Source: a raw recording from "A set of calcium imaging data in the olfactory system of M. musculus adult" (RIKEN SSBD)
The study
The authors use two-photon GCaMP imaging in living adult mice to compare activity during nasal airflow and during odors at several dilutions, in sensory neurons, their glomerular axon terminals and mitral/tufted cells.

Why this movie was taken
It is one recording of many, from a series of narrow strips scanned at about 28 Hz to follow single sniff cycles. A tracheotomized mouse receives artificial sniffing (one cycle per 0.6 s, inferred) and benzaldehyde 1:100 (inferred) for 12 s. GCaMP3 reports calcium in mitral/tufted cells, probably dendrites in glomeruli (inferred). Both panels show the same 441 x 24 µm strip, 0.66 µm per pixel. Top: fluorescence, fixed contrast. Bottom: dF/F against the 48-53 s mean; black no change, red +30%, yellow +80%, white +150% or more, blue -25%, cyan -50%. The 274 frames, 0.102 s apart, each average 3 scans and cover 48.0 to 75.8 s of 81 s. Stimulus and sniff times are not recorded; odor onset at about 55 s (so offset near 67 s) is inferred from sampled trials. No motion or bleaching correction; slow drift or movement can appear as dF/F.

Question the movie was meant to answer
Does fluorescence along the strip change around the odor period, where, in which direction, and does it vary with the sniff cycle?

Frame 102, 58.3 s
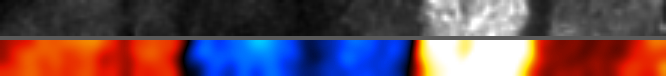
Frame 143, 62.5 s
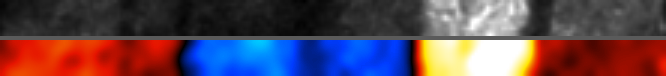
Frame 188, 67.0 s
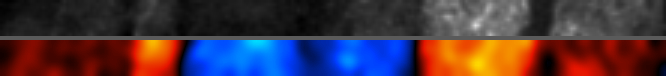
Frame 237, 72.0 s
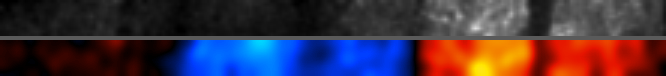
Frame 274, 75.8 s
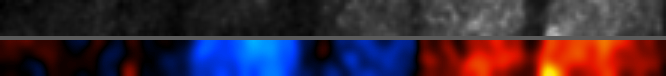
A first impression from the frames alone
Sniff phase appears to flip by about half a cycle after odor, in the region with the delayed rise. Seen: during odor the inner part pulses with the bright glomerulus (both high at 63.1 and 65.4 s, both low at 63.9 and 64.6 s). After odor the relation mostly reverses: the inner part is higher when the bright glomerulus is low (69.4, 71.8, 74.2, 75.8 s) and lower when it is high (70.2, 72.0, 75.0 s), while its mean climbs to 30-40%. The bright glomerulus keeps its period, so the sniff clock did not simply shift. Inference: two inputs of different phase may converge on these tufts, with odor-locked drive giving way to another drive or to inhibition phased with the bright glomerulus. The delayed rise would then be a change of input source as well as a rebound. Caveats: the late modulation is weak, 72.5 s fits poorly, and light from the bright glomerulus could add an in-phase component during odor.

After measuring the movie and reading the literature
Odor may temporarily reverse one patch's sniff timing
In a small patch of one mouse's olfactory bulb, the faint sniff-by-sniff brightening shifts by about half a cycle during an odor and, clearly in two of four trials, goes back afterwards to the timing it had before the odor.

What limits this finding comes first. The post-odor reversal is individually significant in 2 of 4 trials of one strip in one mouse. Leaving out the movie in which it was noticed, the other three pooled give p=0.10, or p=0.013 after gap light is subtracted; the first half of the post-odor period is not significant. Airflow records, blank-odor trials and axon-terminal imaging were not available.

Each artificial sniff drives a ripple in mitral/tufted calcium. The first reader thought that, after benzaldehyde, a patch beside the bright glomerulus began to ripple in opposition to it because its input had changed.

In this movie the opposition is there: the patch lags the bright glomerulus by about 40 degrees late in odor and is near 180 degrees from it after 70.6 s. I referred phases to the pre-odor rhythm of a suppressed glomerulus, because the bright one itself moves from 159 to -122 to -145 degrees. Pooled over four trials, the patch ripples by 2% at -7 degrees before odor, 12% at -168 during it and 3% at 7 after it. Its cycles oppose the odor phase in 31 of 40 before, 0 of 36 late in odor and 31 of 44 after.

The reader's interpretation misses that the opposition is present before odor too. In the two clear trials the post-odor timing is close to the pre-odor timing, so a return to the airflow-only state is the simplest account. That one odor component adds to an unchanged airflow component is sufficient but untested. The delayed rise is real, to about +55% here, but the middle part rises similarly without significant locking, and rise and opposition are only weakly related (rho 0.35, p=0.09). A change of input is therefore unsupported, not excluded.

Light from the bright glomerulus would be in phase and cannot produce opposition. Fitted lateral movement is below 0.2 pixel, and registration leaves the reversal in the two clear trials, although registration was noisy in this movie and axial movement is unmeasured. Detrending and display gamma do not change the phases. Three-scan averaging treats all regions alike; compression was not tested.

Odor-dependent sniff phase is a known class. The nearest paper opened, PMC3432043, reports rat mitral/tufted oscillations that invert during odor; PMC7378796 reports phase advance. The probable source paper could not be read, and its title suggests that this is its subject. What remains new is one patch that seems to return to its airflow phase while its mean rises late, in two of four trials. A blank-odor trial and terminal imaging of the same strip would be the decisive next tests.

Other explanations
1. Noise, slow spontaneous activity and choice of region or stills. About 18% for the post-odor reversal. For: 2 of 4 trials not significant; p=0.10 without the discovery movie; the region was chosen after viewing. Against: the reversal spans x550-620 when a 25-px window slides (p=0.019, <0.001, 0.019, 0.048), and the phase agrees with the pre-odor period. Stills every 0.8 s alias the 0.6 s cycle, but the full trace shows the reversal in movie 12.
2. Change of input source tied to the delayed rise (first reader). About 9%. For: brighter bins are weakly more opposed (rho 0.35, p=0.09, 24 bins). Against: the same phase exists before odor with no rise; the locking is not significant in 69.2-72.5 s, when the mean is already high; mid rises similarly without significant locking.
3. Rhythmic lateral inhibition by B or neighbors as sole cause. About 7%. For: antiphase in air. Against: B's air ripple grows from 2.5 to 19% while the patch's goes only from 2.1 to 3.2%, and antiphase is absent when B is strongest.
4. Optical bleed. About 3%. It is in phase with B, so it cannot create antiphase; it may add to the odor signal, of which 6-13% remains after gap subtraction.
5. Sniff-locked motion. About 3%. Fitted shifts 0.005-0.17 px; phase survives registration in 11 and 12. Against this dismissal: movie 12 post-odor registration was noisy (x sd 1.46 px), and axial motion cannot be measured.

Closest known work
Nearest opened: PMC3432043 (passages read). Rat mitral/tufted cells; 4 of 6 with a positive slow oscillation in control became negative during odor; lateral inhibition proposed. Same: odor can invert respiratory locking. Differs: membrane potential, natural breathing, no delayed post-odor rise in the passages read.
PMC7378796 (passages read): putative mitral cells advance spikes with excitatory odor (268.6 to 206.7 ms), tufted cells barely shift. Same: odor changes sniff phase from an air baseline. Differs: about 60 ms rather than half a cycle; electrophysiology.
PMC6597857 (passages read): artificial inhalation with two-photon imaging; inhalation-linked suppression, also to clean air. Differs: no odor/air reversal in the passages read.
PMC3610170 (passages read): GCaMP2 mitral/tufted imaging; apparent offset responses can follow altered sniffing. Here sniffing was artificial and regular.
PMC8059884 (abstract only, not opened): diverse inhalation-linked glutamate signals on mitral/tufted dendrites.
Left as new: only this instance, a patch whose phase reverses with odor and returns in 2 of 4 trials while its mean rises late.

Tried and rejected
- Clock slip: unlikely; fitted rates agree across the epochs fitted and S1 regains its phase at 74.4 s.
- Display processing: undoing or keeping gamma leaves phases unchanged. The 3-scan mean (0.102 s, about 6 samples per cycle) damps the ripple but applies equally to all regions and epochs, so it should not invert one patch in one epoch (inference). Faster signals such as heartbeat could alias, but would not be expected to lock to sniff phase (inference). Clipping affects up to 10-20% of B pixels at peak, not the dimmer patch. The excerpt starts at 48 s and ends at 75.8 s, so later recovery is unseen. Video compression was not tested.
- Flip of the whole end: rejected (out keeps its phase).
- Withdrawn: my earlier statement that no single trial makes the result. Leave-one-out phases hold, but post-odor significance fails without 11 or 12.
- Comparison region L2 (x138-168): 36% @ 28 in odor to 12% @ -142 at 69.2-72.5 s; after subtracting the gap to its left, 47% @ 40 to 6.8% @ -129, both p<0.001, but 72.5-75.9 s becomes not significant (p=0.24). A stronger phase change than the reported one, though not a return to its pre-odor phase (51 deg; 17 after subtraction).

